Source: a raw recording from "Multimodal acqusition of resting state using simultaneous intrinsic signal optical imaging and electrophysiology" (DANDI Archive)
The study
Sensorimotor cortex of two anaesthetised squirrel monkeys was recorded at rest over 35 sessions, with intrinsic signal optical imaging and a 32-channel linear electrode array at the same time, so that spontaneous blood-related fluctuations can be compared with local neural activity.

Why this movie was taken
It is one recording of that collection, not chosen for its content, and may be uneventful. Adult male monkey CS, 15 years old; array inserted at a motor/premotor site; no stimulus, no dye. Left: still reference photo of the surface vessels, repeated in every frame. Right: reflectance change at 630 nm; mid-gray is none, darker usually means more deoxygenated haemoglobin, brighter less, a slow, indirect sign of neural activity. Single cells are not resolved. Harsh black-and-white speckle is likely glare, the electrode or noise. The clip runs 0 to 159 s, 160 frames, about 1 s apart: raw frames 313-632 of 1800 (2 per second), averaged in pairs, with 0.7 px smoothing. The authors had already processed the signal, apparently filtering it to slow fluctuations. Contrast is fixed at -0.02% to +0.02%. Motion was not corrected by us. Spatial scale is not recorded; the view may be rotated or mirrored. The electrode signal is not shown.

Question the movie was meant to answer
Does reflectance of the cortical surface and its vessels change at rest, and if so where, when and how?

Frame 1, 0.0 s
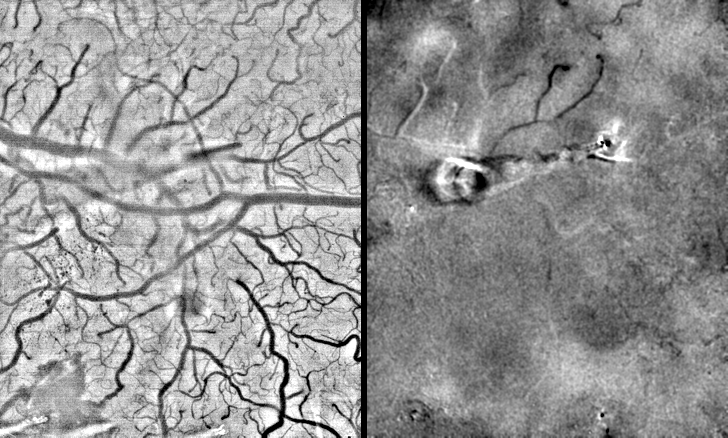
The cortex here is living on a continuous blood supply: pial arteries feed capillary beds around neurons and astrocytes, and venules return partly deoxygenated blood to larger surface veins, probably including many of the darkest vessels in the reference photo. When local neurons become more active, they use oxygen, while neurovascular signalling through astrocytes, interneurons and vessel smooth muscle usually raises flow beyond demand and washes deoxyhaemoglobin out over seconds. Arterioles also oscillate by themselves (vasomotion, near 0.1 Hz in other work), and breathing and blood pressure add to this. The recording asks how such fluctuations arise in a resting, anaesthetised motor/premotor area.

Blood content is already uneven between neighbouring vessels. The two arms of a forked vessel that joins one of the two large central trunks are darker than their baseline, consistent with a vein carrying more deoxyhaemoglobin, or more blood, than average. A side branch of the same trunk is bright along one edge and dark along the other, so its drainage territory is probably in a different phase. The tissue between carries only weak, broad patches, darker and lighter, suggesting modest regional differences in capillary blood. The ringed, high-contrast spot on the trunks is probably glare, and the speckle farther along lies on a straight dark bar that is probably the array itself. One frame cannot show whether any state is rising or falling.

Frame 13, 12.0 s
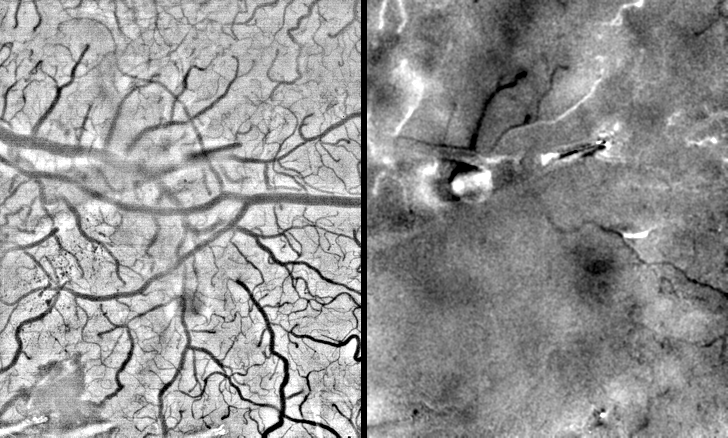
Neighbouring veins are cycling between more and less deoxygenated blood, each on its own schedule, so a single body-wide pressure or breathing wave cannot be the whole cause. The side vein, two-toned in the first note, turns fully dark by 2 s, fades, and is bright by 10 s. That fast reversal is close to the vasomotion rate seen in other work, though slow filtering could favour such rhythms. The forked vein's two arms also separate: the outer one reverses to bright by about 5 s, while the inner fades and only faintly darkens again at 12 s.

Between these veins, a vessel that looks pale in the reference photo darkens first at its far end by 2 s, then down to the trunk by 8–10 s. This order fits deoxygenated blood draining downstream from tissue, supporting a venous identity. Across the central trunks, one tissue patch darkens and fades, then another focal patch darkens at 10–12 s, probably from local oxygen use or reduced inflow. Without the electrode trace, neural activity remains a guess.

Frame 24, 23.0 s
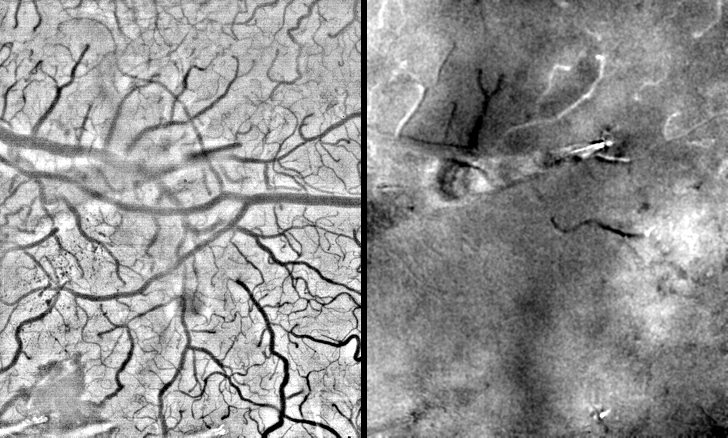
Deoxygenated blood is now being cleared from one tissue territory and carried toward the central trunks. The focal dark patch across the trunks deepens at 14 s, fades by 19 s, and the tissue beside it brightens widely by 21–23 s, probably because fresh inflow now exceeds oxygen use. The winding vein bordering this tissue behaves accordingly: its far segment is dark first, the portion nearer the trunk is darkest at 16–20 s, then the far segment fades while the middle stays dark. That is what a pulse of deoxygenated blood draining toward the trunk would produce. A short tributary joining its middle is meanwhile bright from 10 to 21 s, like the tissue immediately around it, so it probably drains that tissue.

On the opposite side, the inner arm of the forked vein clears, its far end turning bright by 21–23 s. The pale vessel also loses its dark far end, but its own branch point and nearby tissue darken.

The side vein only dims near 16 s and brightens again without turning dark, which weakens my vasomotion reading of a regular 10-s rhythm.

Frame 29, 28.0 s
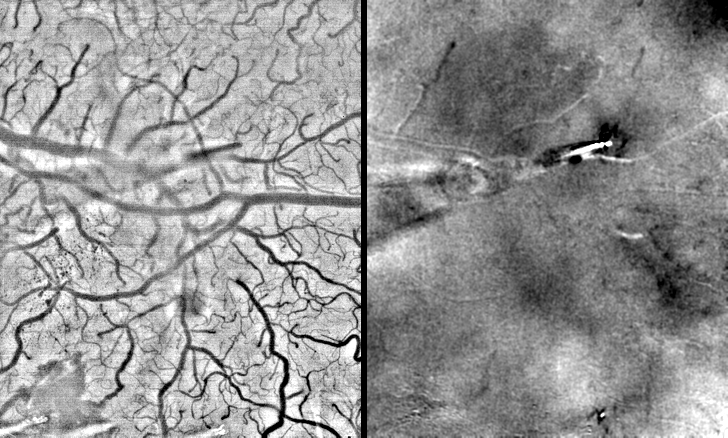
The tissue that had just been flushed with oxygen-rich blood is swinging back, while the vein beside it now begins to receive that cleared blood. The bright territory peaks near 22 s, fades through 25–26 s, and by 28 s much of it, including a focal core, is darker than baseline, so oxygen use probably exceeds inflow again or inflow has dropped. The winding vein loses its dark pulse between 24 and 27 s, and by 27–28 s it reverses, with brightness clearest in its short tributary. That follows the tissue by about 5 s, supports the earlier drainage reading and leaves vein and tissue in opposite states.

Across the trunks, the pale vessel also clears, nearly vanishing by 28 s, yet tissue around it stays diffusely dark. Simple drainage would predict a dark vein here, so mixing from other tributaries or faster venous flow may be masking the tissue state. The side vein darkens at its far end while its lower part stays faintly bright, perhaps a new deoxygenated pulse entering. Tissue at the far corner beyond these veins also darkens strongly, as does the area around the array tip, which was bright until 12 s; movement or glare at the array could contribute there.

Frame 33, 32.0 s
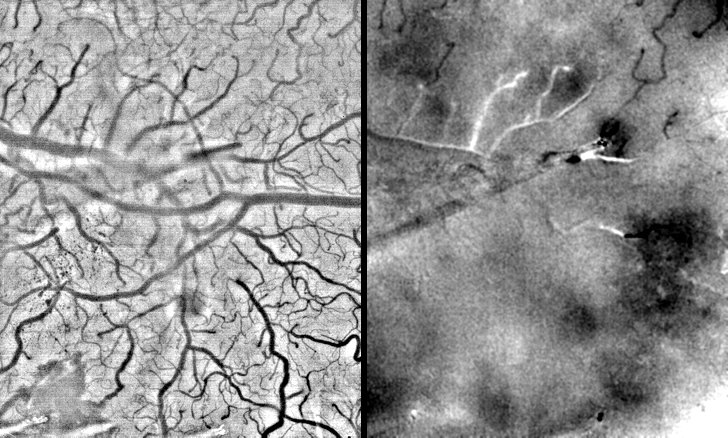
Oxygen-rich blood is now moving down the winding vein, while its short tributary switches to deoxygenated blood. The vein's bright stretch lengthens toward the trunk, and by 32 s the tributary turns sharply dark, beside tissue that has deepened and spread since 28 s and that it probably drains. Oxygen use there still seems to exceed inflow. In the far corner across the trunks, the strongly dark tissue fades while thin vessels beside it darken over 30–32 s, again fitting delayed drainage.

The broad territory around the forked vein clears to a few focal dark patches, one inside the fork, as both arms brighten. Increased flow may be washing out its capillaries, though the preceding dark tissue gives no simple source for this bright blood. The pale vessel brightens along its length within about 2 s, and the brightness continues as a thin stream along the trunk wall on one side of its mouth, as far as the side vein. Blood leaving it and hugging the wall makes it a vein; in another recording of this area, where it lies in focus, it is as dark as its neighbours, so its paleness here is probably blur near the array.

The side vein's dark end has not advanced, weakening my entering-pulse reading.

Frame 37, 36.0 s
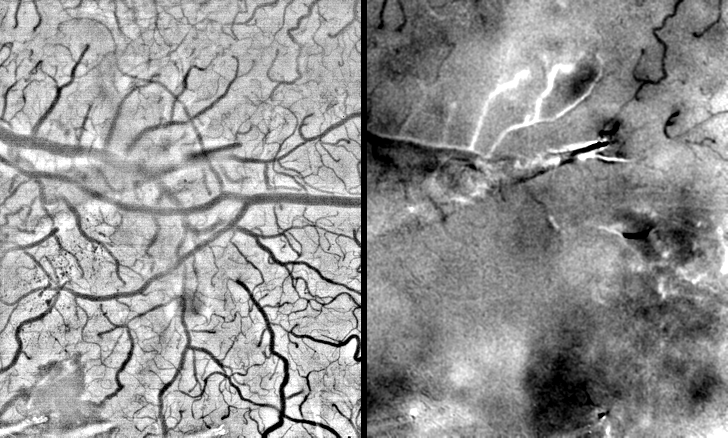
Deoxygenation is shifting from the tissue beside the winding vein to a territory farther from the central trunks. The first patch breaks up over 33–36 s, leaving bright streaks, probably as inflow recovers. The distant territory darkens from 33–34 s and deepens through 36 s, taking in an earlier focal patch. Its sharp side lies roughly along a surface branch and adjoins bright tissue, so it may be a border between supply territories. Higher oxygen use or constricted inflow could explain the darkening.

The winding vein's short tributary stays sharply dark across its whole width, like the dark tissue around it, while the vein it joins stays bright. It is therefore best read as a small vein still draining deoxygenated tissue. In the far corner, tissue clears while thin vessels become darker still, supporting delayed drainage. The forked vein stays bright, and the side vein's dark end fades without travelling downstream.

Along the collecting trunk from 34 s, a bright line runs from the pale vessel's mouth beside a dark band, probably streams from different tributaries flowing side by side before they mix, although blur near the array limits this.

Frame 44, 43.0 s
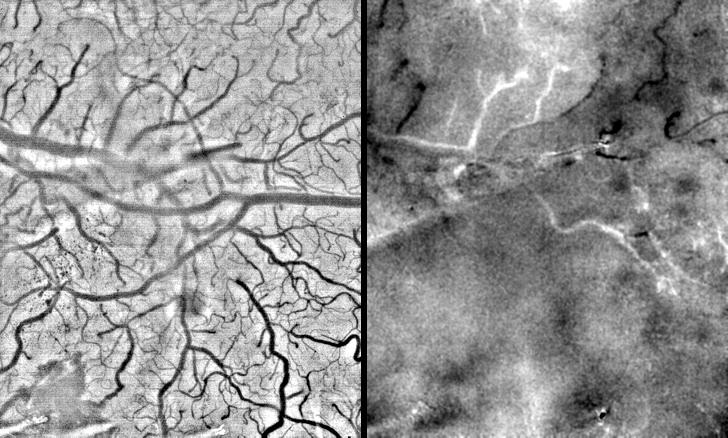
The distant territory is recovering its oxygen balance, while well-oxygenated blood now fills the winding vein down to the collecting trunk. The dark territory peaks at about 37 s, shrinks by 40 s and is only a ragged strip by 43 s, so inflow probably again exceeds oxygen use. The winding vein's bright segment extends trunkward at 38 s and spans its length by 40 s, strongest at 40–42 s. The tissue beside it is only returning to baseline then, so this blood probably comes from the earlier bright phase or from farther upstream, where fine tributaries are also bright. Its short tributary stays dark but shrinks as the tissue around it recovers.

Across the trunks, the focal dark patch inside the fork clears by 40 s and surrounding tissue brightens widely. The outer arm beside that patch then dims and turns dark by 43 s, perhaps carrying the cleared deoxygenated blood, while the inner arm stays bright. In the far corner, thin vessels fade slightly as tissue darkens again.

The dark area's straight edge near the trunks follows no vessel and runs in line with the array, so it is probably optical rather than a supply border.

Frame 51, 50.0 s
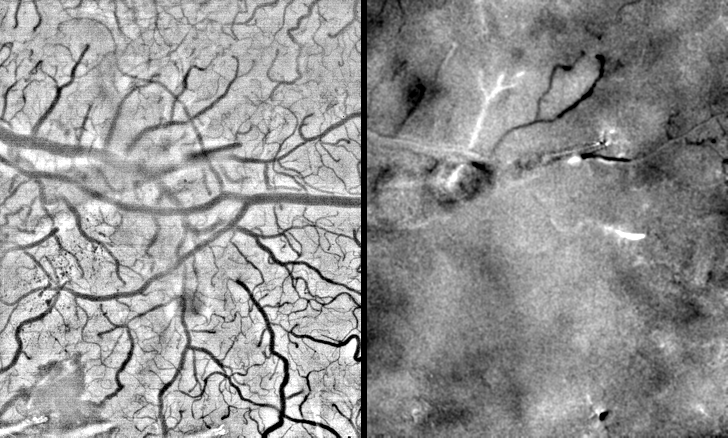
Deoxygenated blood is now draining down the forked vein while tissue inside the fork stays relatively bright. The outer arm's darkness extends from its far end to the fork by about 46 s and along the shared stem by 48–50 s. The inner arm loses its brightness by 45–46 s, then darkens from its far end, reaching the fork by 49–50 s. This tip-to-trunk order strongly supports a venous identity. Darker tissue outside the outer arm is a likely source, but the inner arm's source is unclear; the cleared patch inside the fork would require a long delay. The neighbouring pale vessel stays bright, so the change is local.

Across the trunks, the distant tissue evens out as the winding vein's bright stretch fades. Its short tributary has flipped from dark to bright since about 44 s, shortly after the tissue around it recovered, so it too appears to be carrying replenished blood. Far-corner tissue and its thin vessels largely recover, while tissue around the side vein darkens.

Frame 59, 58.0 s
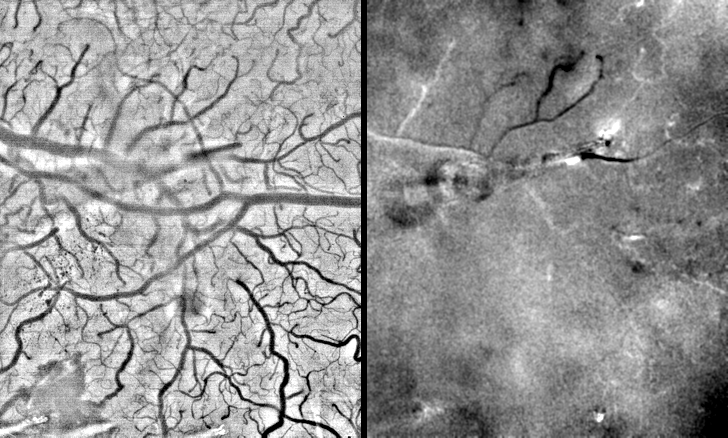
Deoxygenated blood keeps draining through the forked vein, but its main source appears to shift from the outer to the inner arm. The inner arm darkens and appears wider, most at its far end by 57–58 s, while the outer arm weakens as the dark tissue outside it clears, supporting that tissue as its source. The inner arm's source remains unclear.

The pale vessel loses its brightness over 53–55 s; its far branch darkens faintly by 57 s and the darkness reaches its base by 58 s. That tip-to-base order again fits a draining vein. The side vein along the same trunk does the opposite: the dark tissue around it clears by 54 s, and brightness extends to its base by 57 s, probably as replenished blood drains.

Across the trunks, the winding vein's far stretch and its short tributary are briefly bright and then fade. Distant tissue brightens broadly, while the farthest corner darkens from about 54 s and is strongly dark by 56–58 s, so territories still swing independently.

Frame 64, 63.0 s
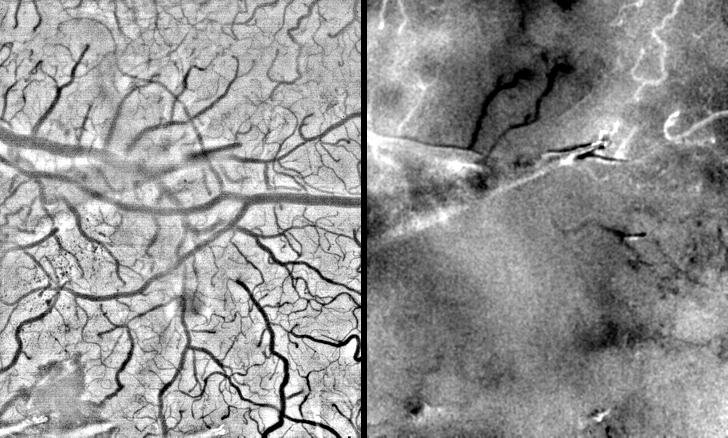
Deoxygenation is concentrating in a territory around the far ends of the forked vein and pale vessel, while tissue on both sides becomes better oxygenated. The pale vessel goes from faintly to strongly dark by 60–62 s within this spreading dark tissue, as a vein draining it would. The same tissue is a plausible source for the inner arm, which stays dark, although the tissue darkens most after that arm did. The outer arm nearly clears by 63 s, its side now bordering brighter tissue. Thin far-corner vessels and a hooked vessel nearby turn bright, consistent with replenished blood or, if arterial, altered inflow.

Across the trunks, a focal patch darkens from 61 s, probably because oxygen use exceeds inflow. The winding vein darkens first around its junction with the short tributary, and the darkness extends trunkward and into fine tributaries by 63 s, so the far patch need not be the source. The short tributary is two-toned, dark along one edge and bright along the other, perhaps because incoming deoxygenated blood has not yet mixed. The dark farthest corner clears by 61 s and then brightens.

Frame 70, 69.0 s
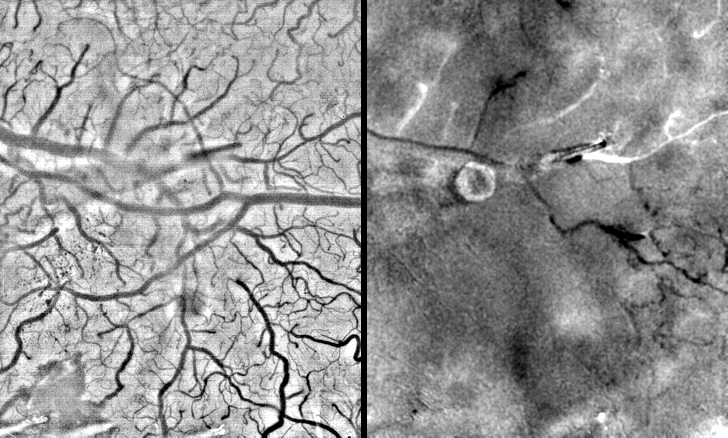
The winding vein is filling with deoxygenated blood down to the collecting trunk, as better-oxygenated blood replaces darker blood in the forked vein. In the winding vein, darkness advances through the bend by 65 s and nears the trunk by 67–69 s. Its far stretch deepens over the same seconds and is darkest slightly later, so the blood probably enters mid-course, from tributaries near the junction, rather than as one pulse from the far end. The focal dark patch beside it fades, and tissue there turns bright from 66 s, so recovering inflow may be pushing out blood depleted earlier; another patch darkens farther from the trunks. The short tributary loses its bright edge and joins the dark stretch.

Across the trunks, the deoxygenated territory shrinks to a core. The inner arm clears by 66–67 s, while the outer arm brightens at its far end from 65 s and down to the stem by 66 s, fitting drainage. The pale vessel instead fades from its base while its far end stays dark; its other, cleaner branch probably dilutes the stem. Its dark blood also runs as a thin stream along the trunk wall. The hooked vessel's brightness extends toward the trunk, favouring a vein.

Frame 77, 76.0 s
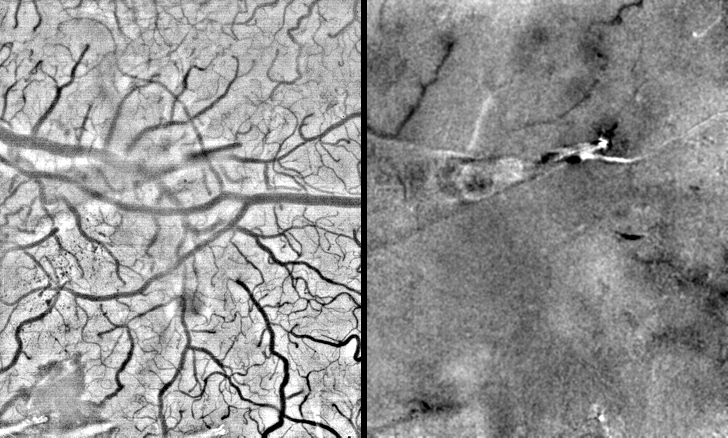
Deoxygenated blood is entering two surface veins that had carried better-oxygenated blood, while tissue differences even out. The side vein loses its brightness by about 72 s; by 74 s it is dark, most clearly at its far end, and the darkness is strong down to the trunk by 76 s. The forked vein's outer arm also switches from bright to dark, near focal dark tissue that could be its source.

The pale vessel does the reverse: its base brightens by 71 s, then one branch by about 73 s and the other by 75 s, as the dark tissue at its far end clears. Base-first change is not simple drainage from the tips, so blood entering near the base, or from the branch that clears first, probably reaches the stem ahead of the rest.

Across the trunks, the winding vein clears trunkward first, from about 75 s, while its far stretch, tributaries and edge tissue stay dark until about 79–81 s. Simple washout from upstream should clear the far end first, so mixing from intervening tributaries or altered flow probably contributes. Its short tributary shrinks but stays dark.

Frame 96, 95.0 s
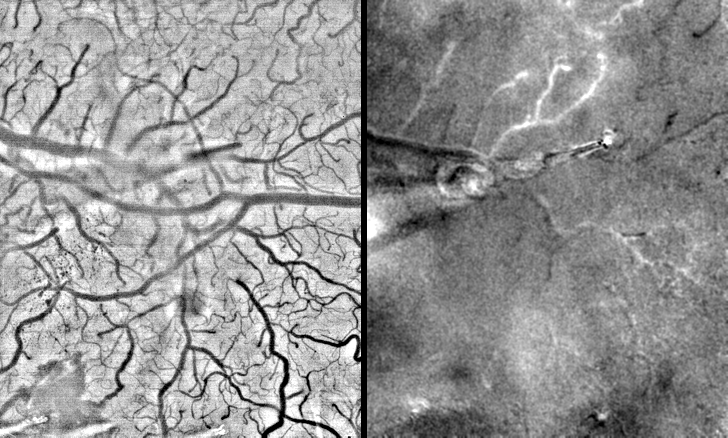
Well-oxygenated blood is draining through two vein networks on opposite sides of the central trunks. Beside the winding vein, tissue brightens by 79 s, probably because inflow exceeds oxygen use. The vein's bright stretch strengthens over 82–86 s, peaks at its far end near 86–88 s and toward the trunk at 92–94 s, and fades first at its far end by 95 s. This is a clear tissue-then-vein sequence.

By 95 s a side branch joining near the trunk is dark, possibly draining the focal patches that were dark at 82–86 s. Below the junction, dark and bright edges run side by side, which could be two poorly mixed venous streams.

Across the trunks, the forked vein's branch tips brighten from 79 s and the whole tree is bright to its base by 92 s, supporting its venous identity. The side vein clears to faintly bright, while the hooked vessel darkens by 86 s and partly recovers, so drainage remains regional. The collecting trunk now carries a dark band beside a thin brighter edge, probably streams from different tributaries, though blur near the array limits that reading.

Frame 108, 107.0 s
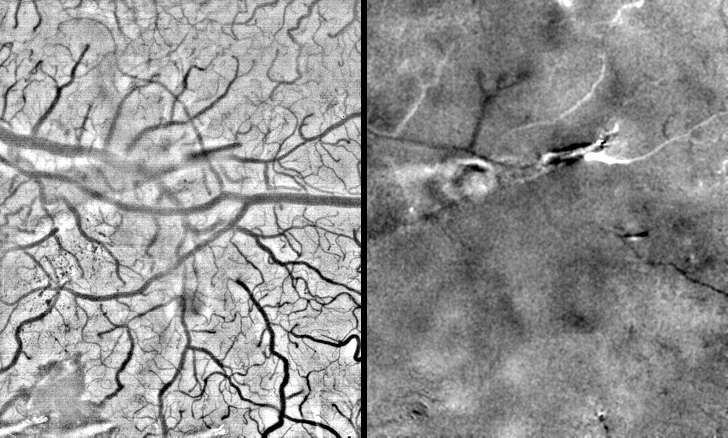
The pale vessel beside the forked vein now swings dark, starting at its base rather than its tips. Its stem darkens by 101–103 s, then its branch point, and its tips darken strongly only at 105–107 s, while a line along the adjoining trunk wall also turns dark, as expected if its blood leaves along that wall. Simple drainage from the tips would give the opposite order, so deoxygenated blood probably enters through small tributaries or tissue near the stem, or the stem holds more blood.

The forked vein switches sources: its outer arm fades first, from the tip, by 99 s, and the inner arm follows; the outer arm rebrightens from 103 s beside tissue bright since 99 s. The side vein similarly fades and returns after nearby tissue brightens, fitting delayed drainage. The collecting vein near the hooked vessel turns bright by 107 s.

Across the trunks, the winding vein loses its bright blood first near the trunk, from about 95–99 s, and its far segment darkens only from 102–105 s, against a simple far-to-near order. Bright tissue there fades and a focal dark patch persists.

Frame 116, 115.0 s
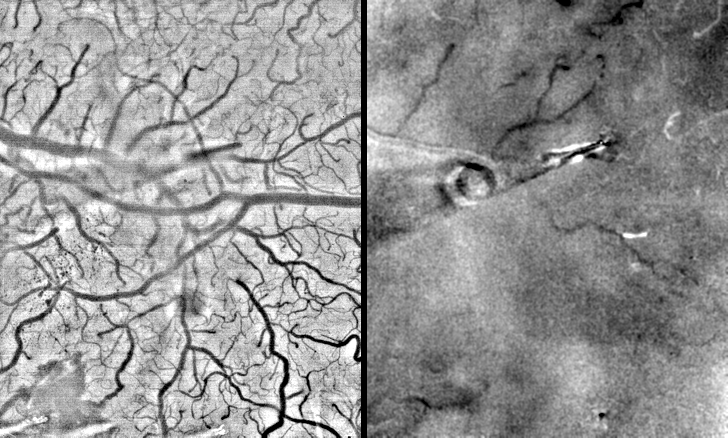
Deoxygenated blood is replacing better-oxygenated blood in several veins on the pale vessel's side. The forked vein loses its brightness by 110 s as dark stretches appear at its inner arm's tip and lower course; the outer arm follows by 111–112 s, and the tree is dark by 114 s. The early lower-course darkening means simple tip-to-base drainage is not the whole explanation. The side vein fades, then turns dark by 114 s, as do thin far-corner vessels beside darkening tissue.

The pale vessel's dark stem thins through 112 s and has nearly gone by 114 s, as the adjoining trunk line turns bright; its tips stay faintly dark, so cleaner blood is probably entering closer to the base.

Across the trunks, dark tissue beside the winding vein spreads by 112 s, probably because oxygen use exceeds inflow. The vein is darkest in its far segment at 108–110 s; that segment then weakens as the darkness shifts trunkward, which fits drainage. Its short tributary turns from dark to bright at 113–114 s, about when the tissue around it recovers.

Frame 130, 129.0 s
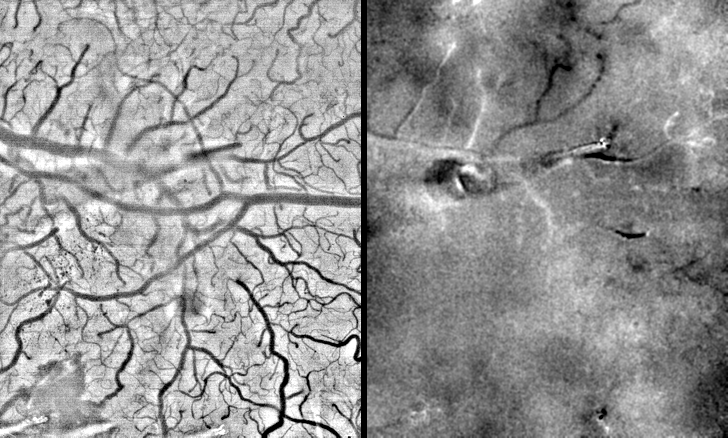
Better-oxygenated blood is moving down the winding vein behind the deoxygenated pulse. Tissue beside its far segment brightens from about 116 s, that segment turns bright by 118–122 s while the trunkward part is still dark or fading, and by 127–129 s the brightness lies near the trunk and the far end is dark again. This far-to-near sequence strongly supports drainage. A focal patch beside the far segment darkens from 117 s, peaks near 120 s and clears by 124 s, probably as inflow recovers; it may feed the new dark pulse, though edge tissue darkens too.

Across the trunks, the side vein brightens along its upper course by 127 s, after nearby tissue was bright; by 129 s its lower course is two-toned, dark beside bright, as that tissue darkens. The pale vessel brightens at its stem from 116–120 s, then along one branch by about 124–126 s, while its other branch stays dark until the end of this interval, so the stem follows the cleaner branch or inputs near it. The forked vein stays dark while tissue inside its fork deepens, then eases after 124 s.

The winding vein's short tributary turns dark between 120 and 123 s, just before the tissue around it does.

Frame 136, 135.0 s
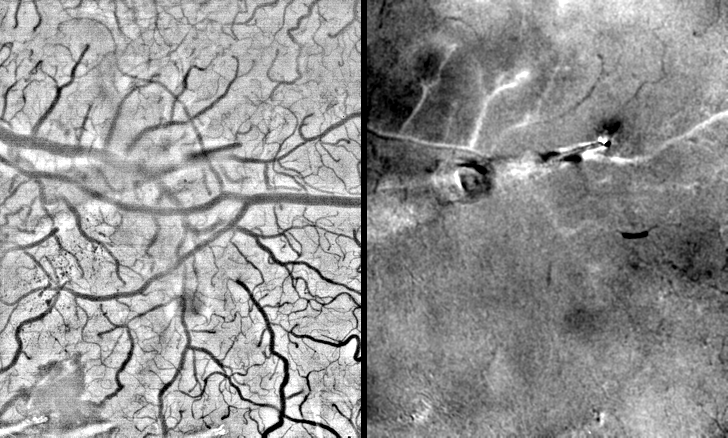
Better-oxygenated blood is reaching the collecting trunk through several veins on the pale vessel's side. The hooked vessel and fine branches near it are bright first, and the larger vein along that course then brightens from 131–132 s and is bright to the trunk by 134–135 s, fitting tributary-to-collector drainage. In the forked vein, the dark inner arm fades by 133 s as tissue inside the fork clears. Its lower course then carries a bright streak beside the outer arm's fading dark one, perhaps two poorly mixed streams. The side vein loses its dark edge and is bright down to its base by 134–135 s, even as surrounding tissue darkens, so its blood probably reflects an earlier tissue state.

The pale vessel's brightness now fills both branches, the last one by about 131 s, and continues as a bright line along the trunk wall from its mouth, so well-oxygenated blood is probably leaving through it.

Across the trunks, the winding vein's bright stretch fades while its far end carries dark blood from the dark tissue spreading around it. Its short tributary stays dark, like that tissue. A separate focal patch darkens from 132 s as the farthest corner clears.

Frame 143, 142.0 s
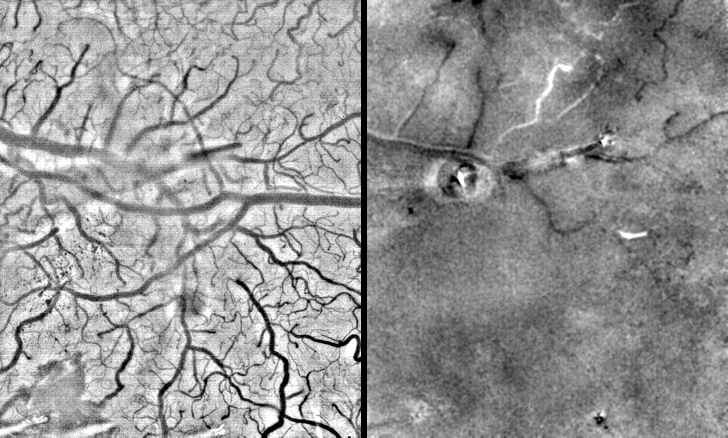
The side vein and pale vessel are reversing, apparently for different reasons. The side vein, still bright at 135 s, loses its brightness and by 142 s is dark at its far end but bright at its base, while the dark tissue around it clears from 138 to 142 s. That is what delayed drainage of deoxygenated blood would produce. The pale vessel's stem and one branch are dark by 140–141 s, while its other branch holds fading brightness until about 143 s, so the stem is again following the branch that changed first.

Across the trunks, deoxygenated blood reaches the trunkward part of the winding vein: its sinuous near stretch, bright earlier, turns dark from 137–140 s, about 10 s after its far end darkened at 126–127 s. This is a strong far-to-near drainage sequence. Tissue around its far end now recovers, and the short tributary flips to bright at about 140 s with it.

The forked vein's inner arm brightens strongly from 136 s, and its outer arm turns from dark to bright by 140 s, so replenished blood probably drains there. The hooked vessel and adjoining vein turn dark.

